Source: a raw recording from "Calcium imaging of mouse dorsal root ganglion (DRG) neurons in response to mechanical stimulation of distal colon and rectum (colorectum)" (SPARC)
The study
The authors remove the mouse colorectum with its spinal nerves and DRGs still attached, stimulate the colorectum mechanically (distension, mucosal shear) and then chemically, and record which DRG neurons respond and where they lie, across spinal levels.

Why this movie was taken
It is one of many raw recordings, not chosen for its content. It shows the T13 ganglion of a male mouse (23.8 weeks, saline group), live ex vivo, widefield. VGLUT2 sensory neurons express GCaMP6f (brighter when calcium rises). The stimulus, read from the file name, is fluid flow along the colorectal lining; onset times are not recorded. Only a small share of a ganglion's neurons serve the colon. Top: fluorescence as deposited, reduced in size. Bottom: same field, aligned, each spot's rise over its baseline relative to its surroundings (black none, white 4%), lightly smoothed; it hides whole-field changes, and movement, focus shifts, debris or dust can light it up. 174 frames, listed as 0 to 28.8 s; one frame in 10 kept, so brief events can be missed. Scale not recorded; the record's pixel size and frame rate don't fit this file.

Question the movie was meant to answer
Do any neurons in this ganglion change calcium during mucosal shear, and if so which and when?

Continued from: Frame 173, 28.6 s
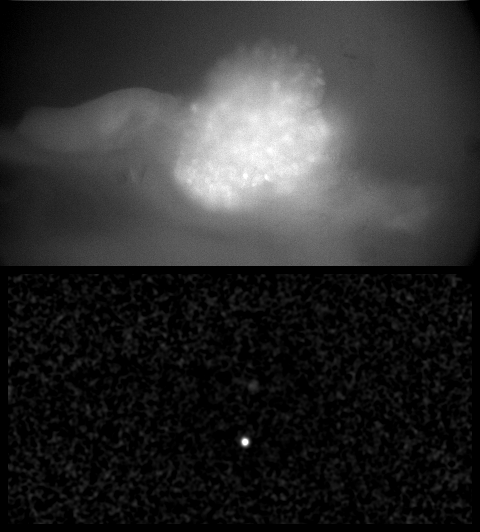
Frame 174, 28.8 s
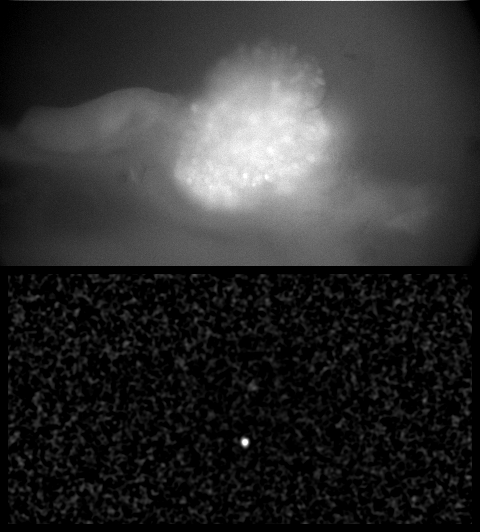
The ganglion ends the recording much as it stood at 28.6 s, with the margin neuron alone holding strongly raised calcium. Its GCaMP6f signal is still past the display limit in the same place, so spikes probably continue to balance extrusion, and the movie stops before this cell recovers. The second neuron's remainder is little above flicker, as expected if its last load is nearly cleared. Flicker has risen across the whole field, including outside the ganglion, so it is imaging noise rather than recruitment.

To the movie's question: a few neurons do change calcium, chiefly the first and second, which neighbour each other, the fourth and fifth in mid-recording, the sixth and seventh late, and the margin neuron in repeated episodes. They do so on separate schedules while most of the ganglion stays quiet. Shear-driven afferents and spontaneous firing both remain possible; stimulus times or a no-flow control would be needed to separate them.

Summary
This T13 ganglion holds somata of sensory neurons. When spikes invade a soma, calcium enters and GCaMP6f brightens; pumps and exchangers then clear it, usually within 1-2 s in DRG somata (PMC6513768). Most VGLUT2 neurons stayed at baseline throughout, but seven sites changed. The first neuron was raised from 0.0 s, dipped near 5 s, recovered by 8.8 s, was nearly clear by 12.8 s and silent from about 15 s. The second, beside it, fired short bursts of 1-2 s throughout (peaks at 3.5, 9.3, 21.5, 22.6, 24.1, 25.5 and 28.0 s, with weaker ones between). The third, near the margin, rose at 7.3-11 s and 12.8-14 s, strongly at 15.3-22 s with a second peak near 19 s, and again from 23.1 s, staying around the display limit from about 25.5 s to the end. A broad fourth neuron was active weakly from 12 s and strongly at 17-22 s, a fifth at 14.3-20 s, a faint sixth on and off from 19.5 to 26 s, and a compact seventh from 23.7 s to nearly the end. The tissue moved less than a tenth of a soma's width and kept its sharpness, so these are calcium changes rather than drift or focus.

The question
Partly answered. Some neurons do change calcium, and each event can be given to a fixed site. The first, second, third, fourth and seventh are secure; the fifth is weaker but compact, and the sixth is weak but recurs in place. The drawn-out patch near the edge, fading over the first half, is not shown to be a neuron.

The movie does not show whether shear caused any of this. Stimulus times are missing, activity was already present at 0.0 s, and onsets were scattered. Other recordings of this ganglion urge caution: the second, fourth and fifth sites were also active in the recording labelled as probable distension in this focal plane, and the second in every one of the three others examined. The margin neuron showed no rise in the other shear recording of this plane. Serving the colon is unproven.

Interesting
1. Different neurons took turns: the first worked early, the fourth and fifth mid-recording, the seventh late. This could mean recruitment at different thresholds, movement of the stimulus along the colon, or chance. I am confident that the sites differ, but unsure why. Repeated timed shear with fixed cell outlines, plus no-flow controls, would test it.

2. The margin neuron's episodes grew, from under 2% at 7.8 s to past the 4% limit at 16 s and a plateau of about three seconds at the end. It could be sensitising, receiving a longer stimulus, or firing spontaneously. Mucosal afferents are described as silent at rest and answering light stroking with a brief burst (PMC6288476), so a long plateau is not their textbook response. Its cause is a guess. Unsaturated traces, repeated identical flow steps and simultaneous axon recording would separate these.

3. The second neuron's bursts first came about three seconds apart, with weak ones near 6.7 and 12.2 s between the strong ones, and became closer late on. Activity under both stimuli does not fit a splanchnic mucosal afferent, since mucosal afferents ignore distension and the class answering both is described as absent from the splanchnic pathway (PMC6288476). Ongoing spontaneous bursting is therefore a reasonable guess, held with low confidence. It rose alongside the seventh neuron at 24 s and then diverged, which argues against tight coupling through satellite glia. Long no-stimulus recordings and colon retrograde labelling would help.

